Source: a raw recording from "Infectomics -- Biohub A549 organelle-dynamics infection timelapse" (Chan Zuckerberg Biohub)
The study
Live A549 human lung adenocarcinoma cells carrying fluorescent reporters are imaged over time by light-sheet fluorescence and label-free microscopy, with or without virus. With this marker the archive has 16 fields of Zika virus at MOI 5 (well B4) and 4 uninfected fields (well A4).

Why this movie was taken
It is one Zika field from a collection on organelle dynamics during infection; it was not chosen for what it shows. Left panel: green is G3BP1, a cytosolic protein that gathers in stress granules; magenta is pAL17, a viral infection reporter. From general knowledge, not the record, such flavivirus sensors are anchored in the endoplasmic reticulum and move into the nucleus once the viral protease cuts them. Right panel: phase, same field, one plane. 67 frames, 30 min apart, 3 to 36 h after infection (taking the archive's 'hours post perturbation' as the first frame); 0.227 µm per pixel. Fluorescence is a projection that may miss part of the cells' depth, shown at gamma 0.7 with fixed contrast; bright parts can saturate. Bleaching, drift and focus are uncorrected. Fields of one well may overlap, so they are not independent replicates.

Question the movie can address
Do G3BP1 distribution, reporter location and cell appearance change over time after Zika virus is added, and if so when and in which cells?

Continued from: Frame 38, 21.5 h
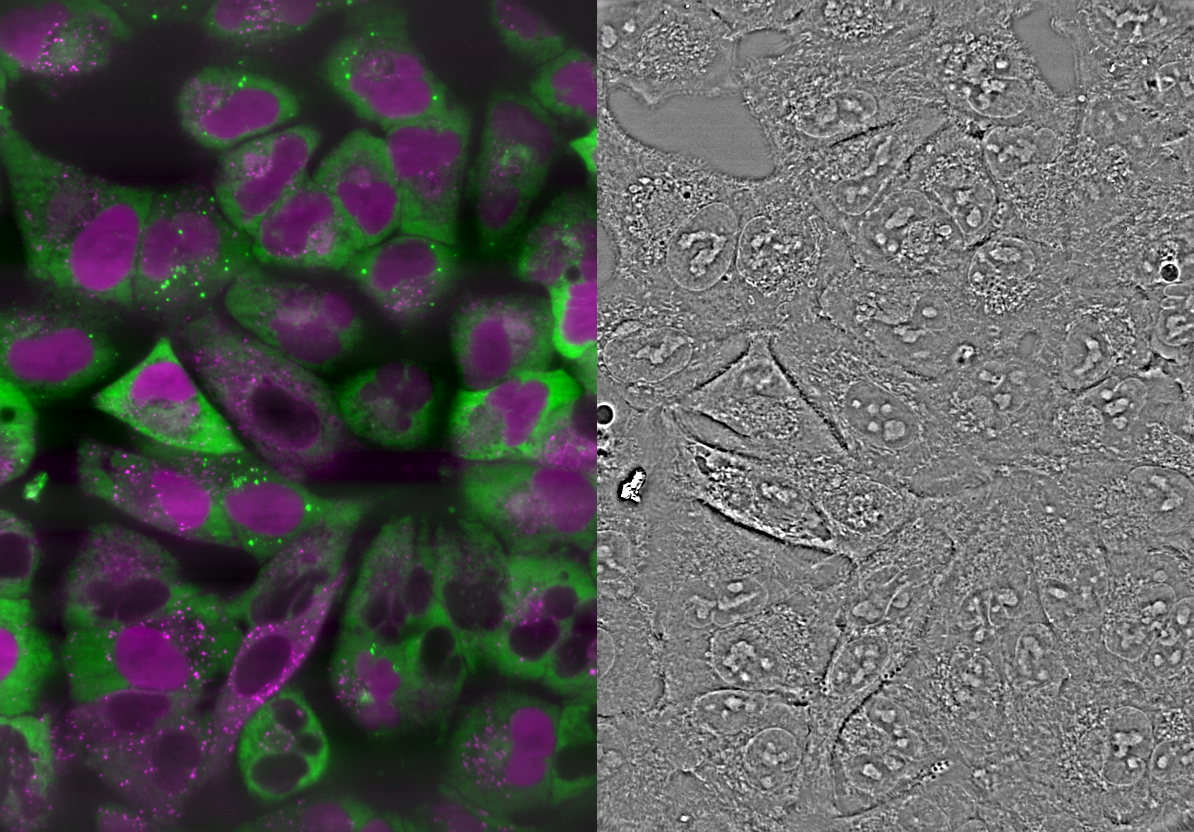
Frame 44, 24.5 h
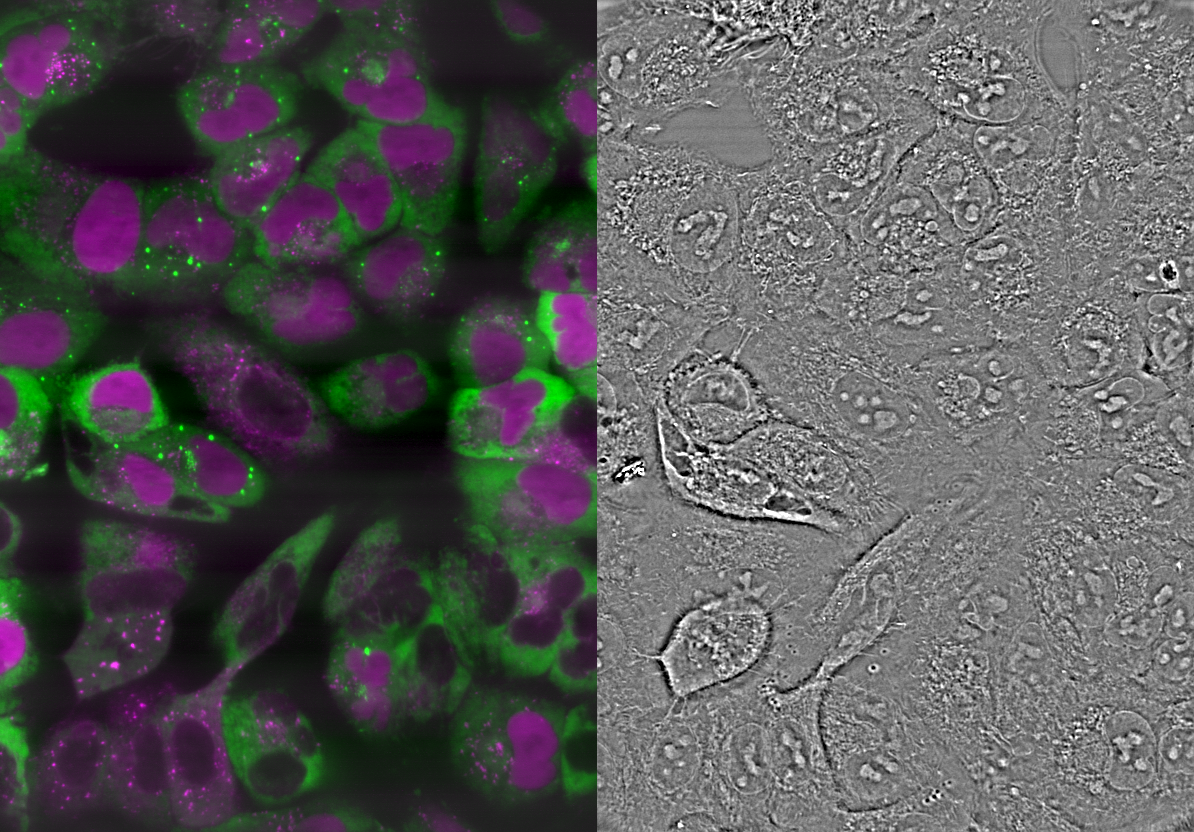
A granule-bearing cell with high nuclear pAL17 is probably entering mitosis, so neither raised reporter nor stress granules has stopped its cell cycle. At lower left, this cell forms bright G3BP1 granules around 23.0–23.5 h. By 24.0 h its granules, clear nucleus and nuclear reporter are gone together, leaving dim, evenly spread G3BP1 and bright pAL17 puncta, and by 24.5 h it is pulling in its edges on retraction fibres. Envelope breakdown would release the nuclear reporter and mix the two proteins, and stress granules can dissolve at mitosis. Membrane leakage could also dim both proteins, but the intact outline and retraction fibres make it less likely; a chromosome bar is not yet visible, and division would yield daughters soon.

The puncta-rich cell, also with a reporter-filled nucleus, contracts and blebs from about 23.0 h, with G3BP1-free pockets that could be vacuoles or gaps. This may be early damage, though no marker gives its cause. Its partner keeps its granules, several large and bright. The compact cell above rounds only at 24.5 h, with its nucleus intact. The mid-field spindle cell keeps a low-pAL17 nucleus and no granules, preserving the earlier association.

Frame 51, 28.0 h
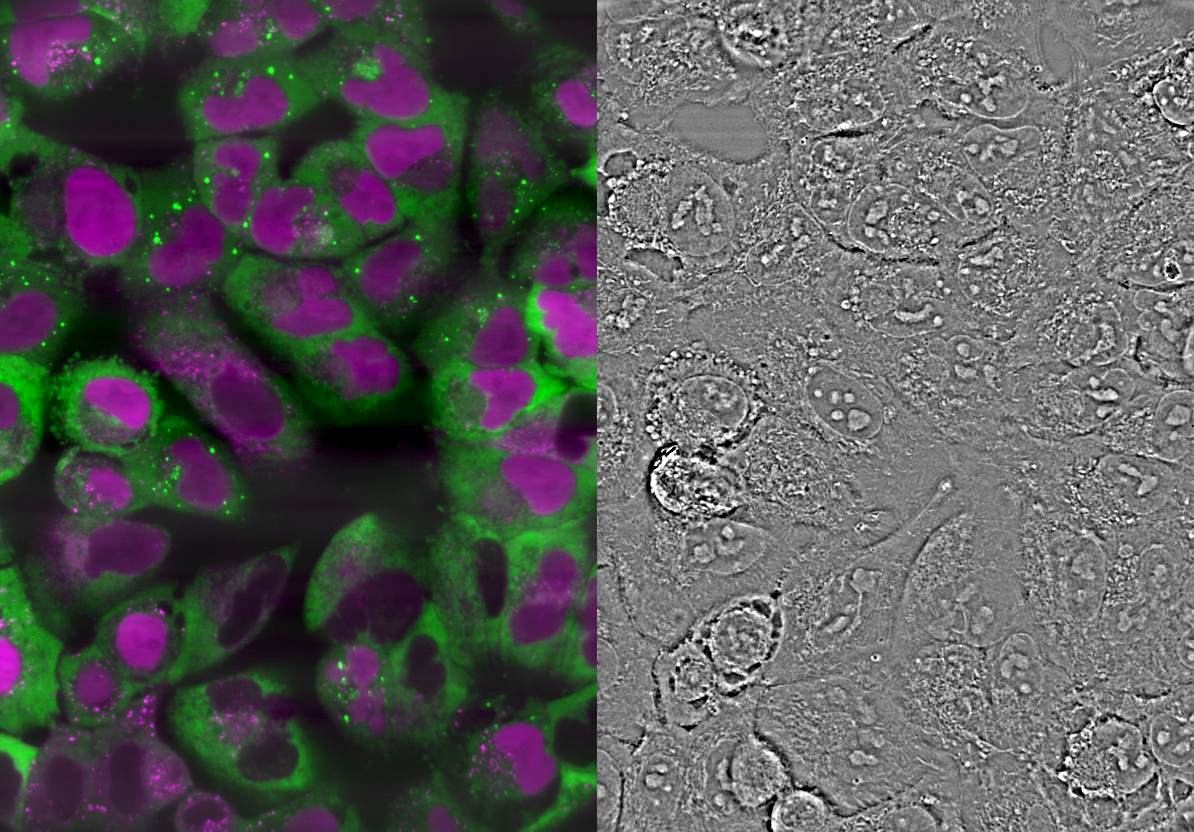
The lower-left cell with raised nuclear pAL17 completes mitosis, but slowly. It is round by 25.0 h, phase shows an aligned chromosome plate at 25.5–26.0 h, and it is two cells by 26.5 h, about 2.5 h after its nucleus was lost at 24.0 h; cells earlier in this movie took about an hour. One case cannot say whether infection delayed it. Reporter refills one daughter's nucleus by 27.0 h and both by 27.5 h, one brighter. This fits a soluble reporter fragment, dispersed at envelope breakdown and re-imported, though it does not prove cleavage. The parent's bright granules are not evident in the daughters, consistent with mitotic dissolution. A low-nuclear-pAL17 cell at the lower edge is round by 27.0 h and splits by 27.5 h, so division persists.

The flat cell above the first pair gains nuclear pAL17 gradually without dividing, as does a nucleus at lower right, and the mid-field spindle cell starts to, suggesting later protease activity in these cells.

In an upper cell, G3BP1 gathers into a cluster cupped in a notch of its reporter-filled nucleus by 28.0 h, unlike the scattered granules. The puncta-rich cell retracts into a compact body but keeps its nucleus; death is unproven. Its partner keeps granules throughout. The compact cell spreads, then blebs all around by 28.0 h.

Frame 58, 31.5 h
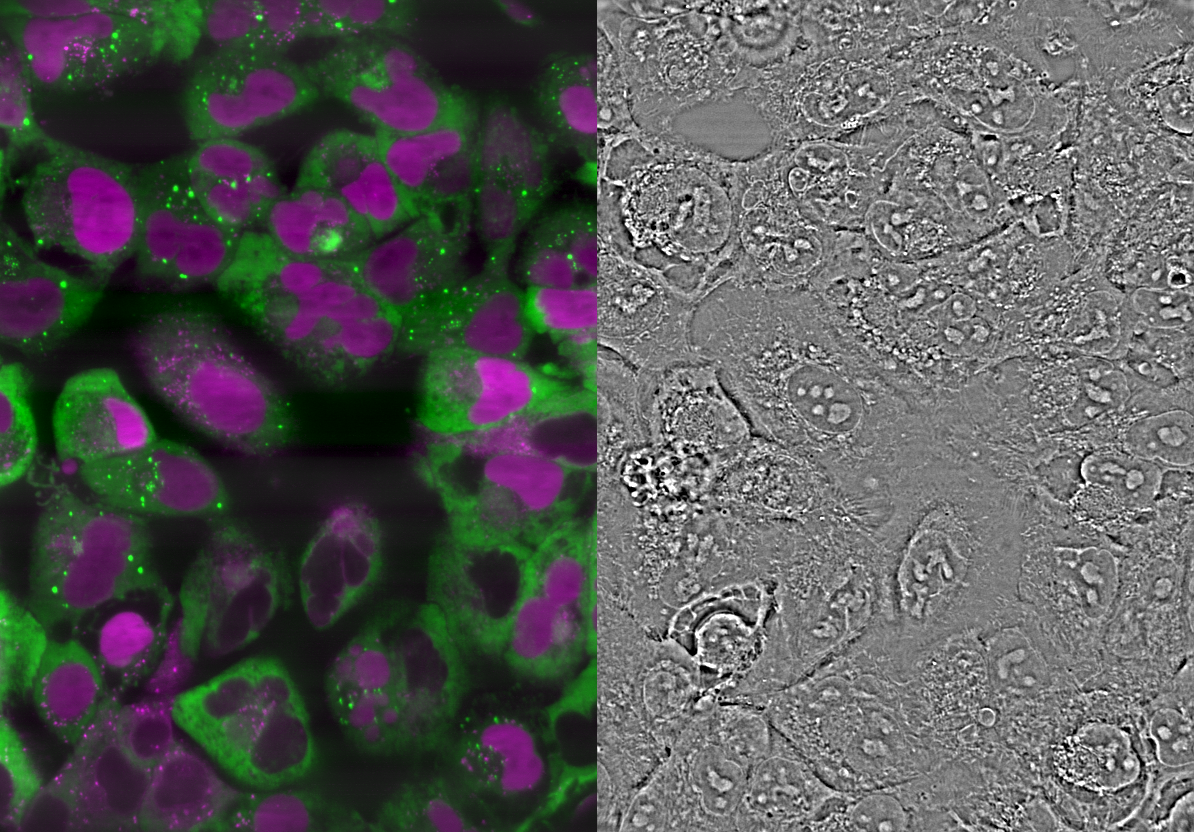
The first clear death occurs in a cell that had shown protease-like reporter signal. The puncta-rich cell stays compact with a dim pAL17 nucleus through 30.0 h, then by 30.5 h is a cluster of G3BP1-containing bodies that disperses. This looks like apoptosis, though no marker tests it, and one death cannot be assigned to Zika. Its partner keeps its granules and survives.

The spindle cell, my low-pAL17 comparison, now converts: its nuclear signal about doubles between 28.0 and 31.5 h without division, ending clearly brighter than the cytoplasm, which favours cleavage and nuclear import over mitotic mixing. The flat cell above the lower-left pair, whose nuclear pAL17 rose earlier, forms G3BP1 granules by 30.0 h that persist, suggesting that stress can follow protease activity.

In the upper cell with the notched nucleus, the G3BP1 cluster compacts and brightens into a single body about 7 µm across. It is far larger than the stress granules, so it may be G3BP1 concentrated in a perinuclear viral compartment; in other work Zika remodels ER into a compartment beside the nucleus [PMC13517270]. The compact cell stops blebbing by 31.0 h, its nucleus pressed into a crescent by a G3BP1-poor mass, so the two masses may differ. G3BP1-poor spaces enlarge around the brighter lower-left daughter's nucleus; these may be vacuoles or retraction gaps. Two low-pAL17 cells below mid-field contract without clear granules, so shape change alone does not mark infection.

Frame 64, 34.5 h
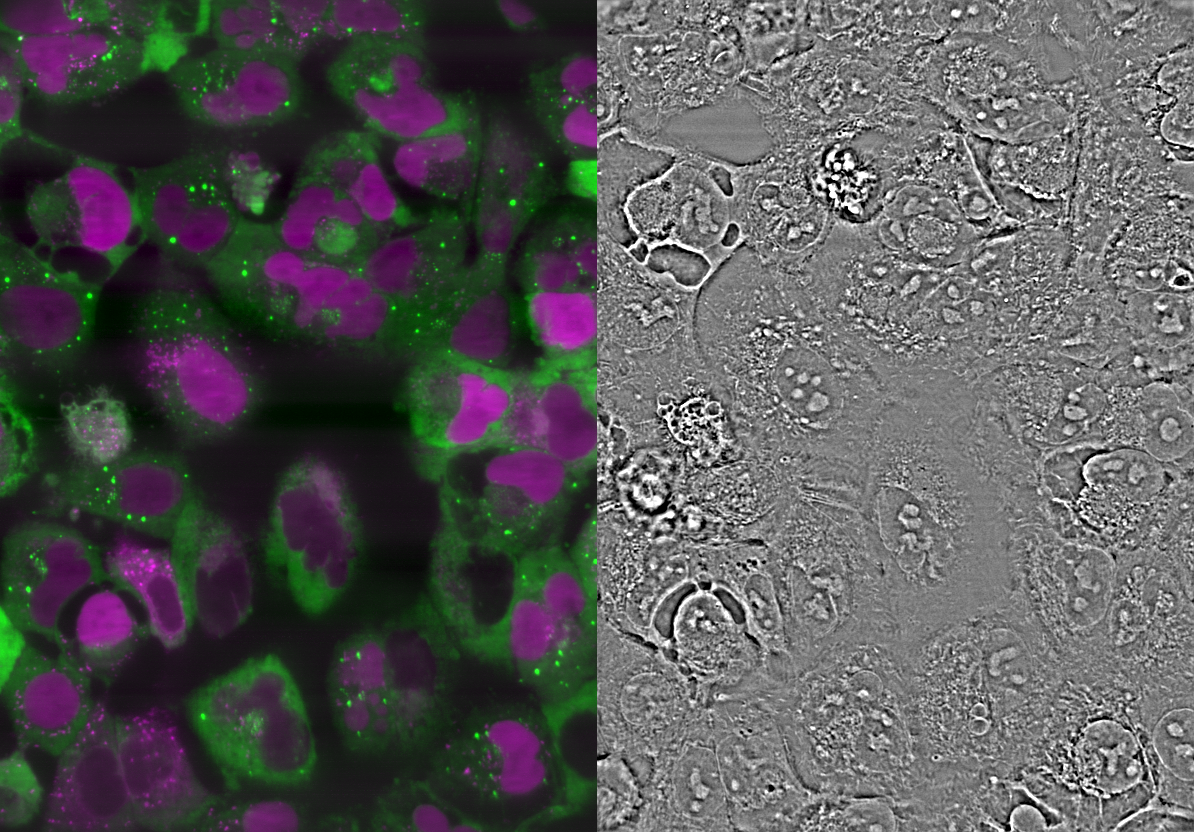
Two more cells die, both after raised nuclear pAL17, so late damage is no longer a single case, though these few deaths cannot be assigned to Zika. The compact cell forms G3BP1-free bubbles at its margin by 32.5 h, then its nucleus shrinks while cytoplasmic G3BP1 dims. By 34.0 h nuclear pAL17 has lost its boundary, leaving a granular remnant. Falling signal suggests membrane leakage, so its earlier blebbing was recoverable but its final collapse was not. An upper granule-bearing cell collapses faster, between 33.0 and 33.5 h.

A pAL17-rich cell migrates up beside the lower-left pair with its nucleus still darker than its cytoplasm; high reporter load alone therefore does not fill nuclei, supporting cleavage elsewhere. The angular low-pAL17 cell near the lower edge gains a few G3BP1 granules by 34.0 h, so stress may sometimes precede detectable cleavage.

The upper-left cell's nucleus is pressed aside by a G3BP1-poor mass, possibly remodelled ER, while surrounding spaces open that may be vacuoles or retraction gaps.

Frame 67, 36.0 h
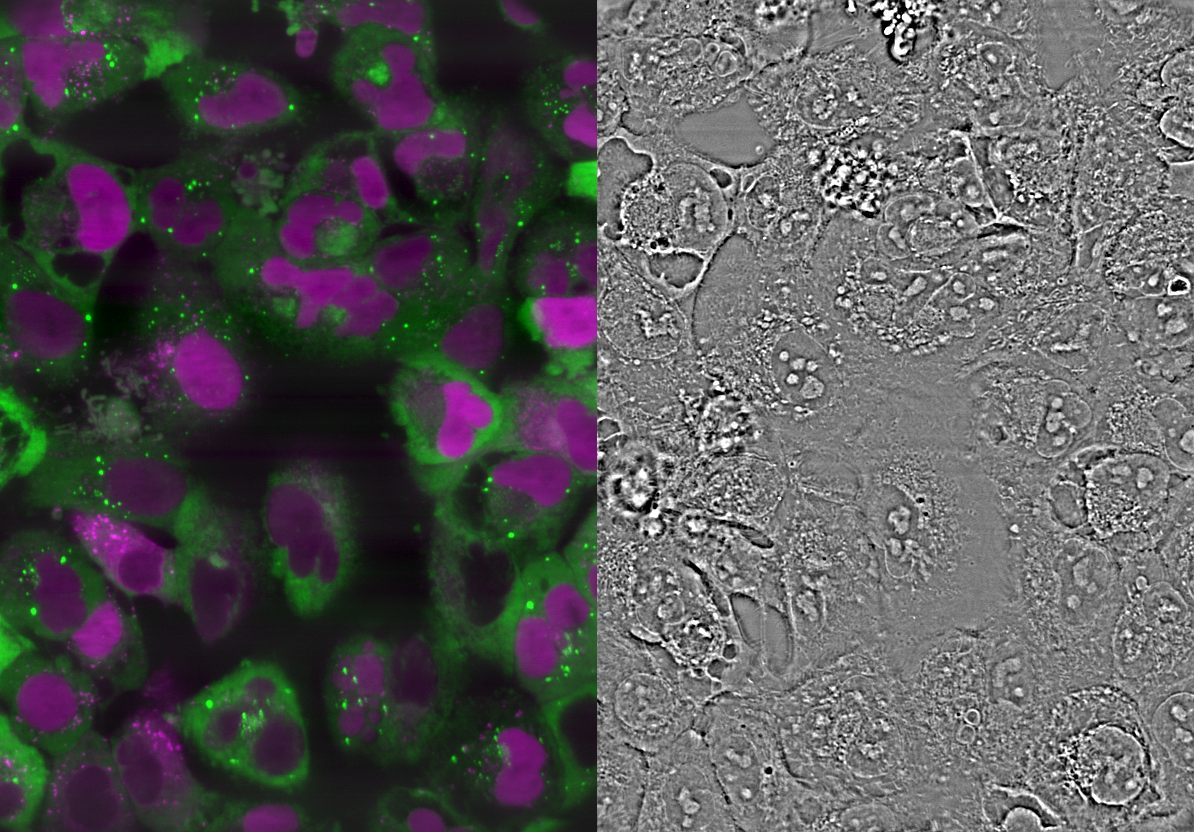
By 36 h the cells are in mixed states: about two thirds of nuclei hold more pAL17 than their surroundings, many cells keep G3BP1 granules, and a few have died. At the upper edge a granule-bearing cell with a reporter-filled nucleus is still spread at 35.0 h; by 35.5 h it has gone, leaving bare substrate and rounded fragments that carry G3BP1 and pAL17. This is a death in place, though its cause is not shown.

The angular cell near the lower edge builds more and larger granules between 35.0 and 36.0 h while its nuclear pAL17 stays far below that of converted cells. This keeps open the idea that stress can precede detectable cleavage, but its nuclei have brightened slightly, so a little cleavage cannot be excluded. The migrating pAL17-rich cell keeps a nucleus darker than its cytoplasm, so reporter load alone still does not fill nuclei.

The brighter lower-left daughter recovers: the spaces around it close by 35.5 h as it flattens, which favours retraction gaps over lasting vacuoles. The dead compact cell fades and leaves curled strands, probably membrane remnants.

No mitosis is evident. In uninfected fields imaged alongside, nuclei stay darker than their cytoplasm and granules stay rare through 36 h, so both responses go with virus rather than time in culture; the deaths are too few to assign.

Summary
Zika polyprotein is made at the ER and cut partly by NS2B-NS3; the pAL17 reporter probably turns that protease activity into nuclear signal. Double-stranded RNA can halt translation and gather G3BP1 into stress granules, unless the virus suppresses them. From 3 to about 12 h these A549 cells looked unstressed: G3BP1 was diffuse, pAL17 was mainly in puncta, and cells divided normally. Nuclear pAL17 then rose cell by cell, hinted at 13 h and clear by 14 h in three undivided cells, and exceeded the surrounding cytoplasm in about half the nuclei by 21.5 h. Probable stress granules appeared from 15.5–16 h, fluctuated in some cells and persisted in others; bright granules in the field rose from about 3 before 12 h to 25 at 18 h, 51 at 21.5 h and 144 at 36 h. Mitosis still occurred at 24–27.5 h, even in a granule-bearing cell with a reporter-rich nucleus, though that division took about 2.5 h. Four cells with raised nuclear pAL17 collapsed between about 30 and 35.5 h, after reversible contraction or blebbing in two of them. At 36 h about two thirds of nuclei were reporter-rich and responses remained uneven.

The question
Largely answered. Nuclear pAL17 rises from 13–14 h, although the mid-field spindle cell starts only at about 27–28 h and is clearly converted by 31 h, and the migrating reporter-rich cell never converts. G3BP1 granules begin around 15.5–16 h, mostly in cells with raised nuclear pAL17; the angular lower-edge cell is an exception. In four uninfected fields the median nuclear-to-cytoplasmic pAL17 ratio stays near 0.6–0.8, and granule-like spots never exceed about 18 per field. A second Zika field shows both changes, with granules later and fewer. So both accompany virus rather than time or imaging, with the limits that each condition is one well, fields may overlap, and the reporter's design is inferred. Appearance is the weakest marker: uninfected cells also round and bleb, and low-pAL17 cells here contract. The deaths are too few to attribute. The 3.0, 14.0, 21.5 and 36.0 h frames show the sequence.

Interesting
First, granules form without added stress, whereas fixed Vero cells infected with Zika showed none and resisted arsenite-induced granules [PMC5531678]. Granules and nuclear reporter also separate: the angular cell builds granules with low nuclear pAL17, while some reporter-rich nuclei lack them. Cell type, short-lived granules missed in fixed cells, raised G3BP1 or bystander stress could explain this. The mismatch is fairly certain, its cause unknown. Viral RNA staining with other granule markers, eIF2α phosphorylation and PKR knockout would test it.

Second, several late nuclei are crescent-shaped around a mass. In one upper cell G3BP1 gathers in the notch from about 28 h into a body roughly 7–8 µm across; in others, such as the upper-left cell, the mass is G3BP1-poor. Zika remodels ER into a compartment beside the nucleus [PMC13517270], which could press on it and sometimes draw in G3BP1. I am confident of the G3BP1 body, less so of its cause, because lobed nuclei are also common in uninfected fields. ER, NS3 and double-stranded RNA imaging would test it.

Third, pAL17 puncta fall from about 790 per field at 9 h to about 160 at 36 h, and to a similar number in the second Zika field, but stay at 410–610 in uninfected fields. Bleaching alone is therefore unlikely; cleavage may drain the punctate pool, or infection may cut reporter synthesis. An uncleavable reporter, a protease inhibitor and lysosome labelling would help.

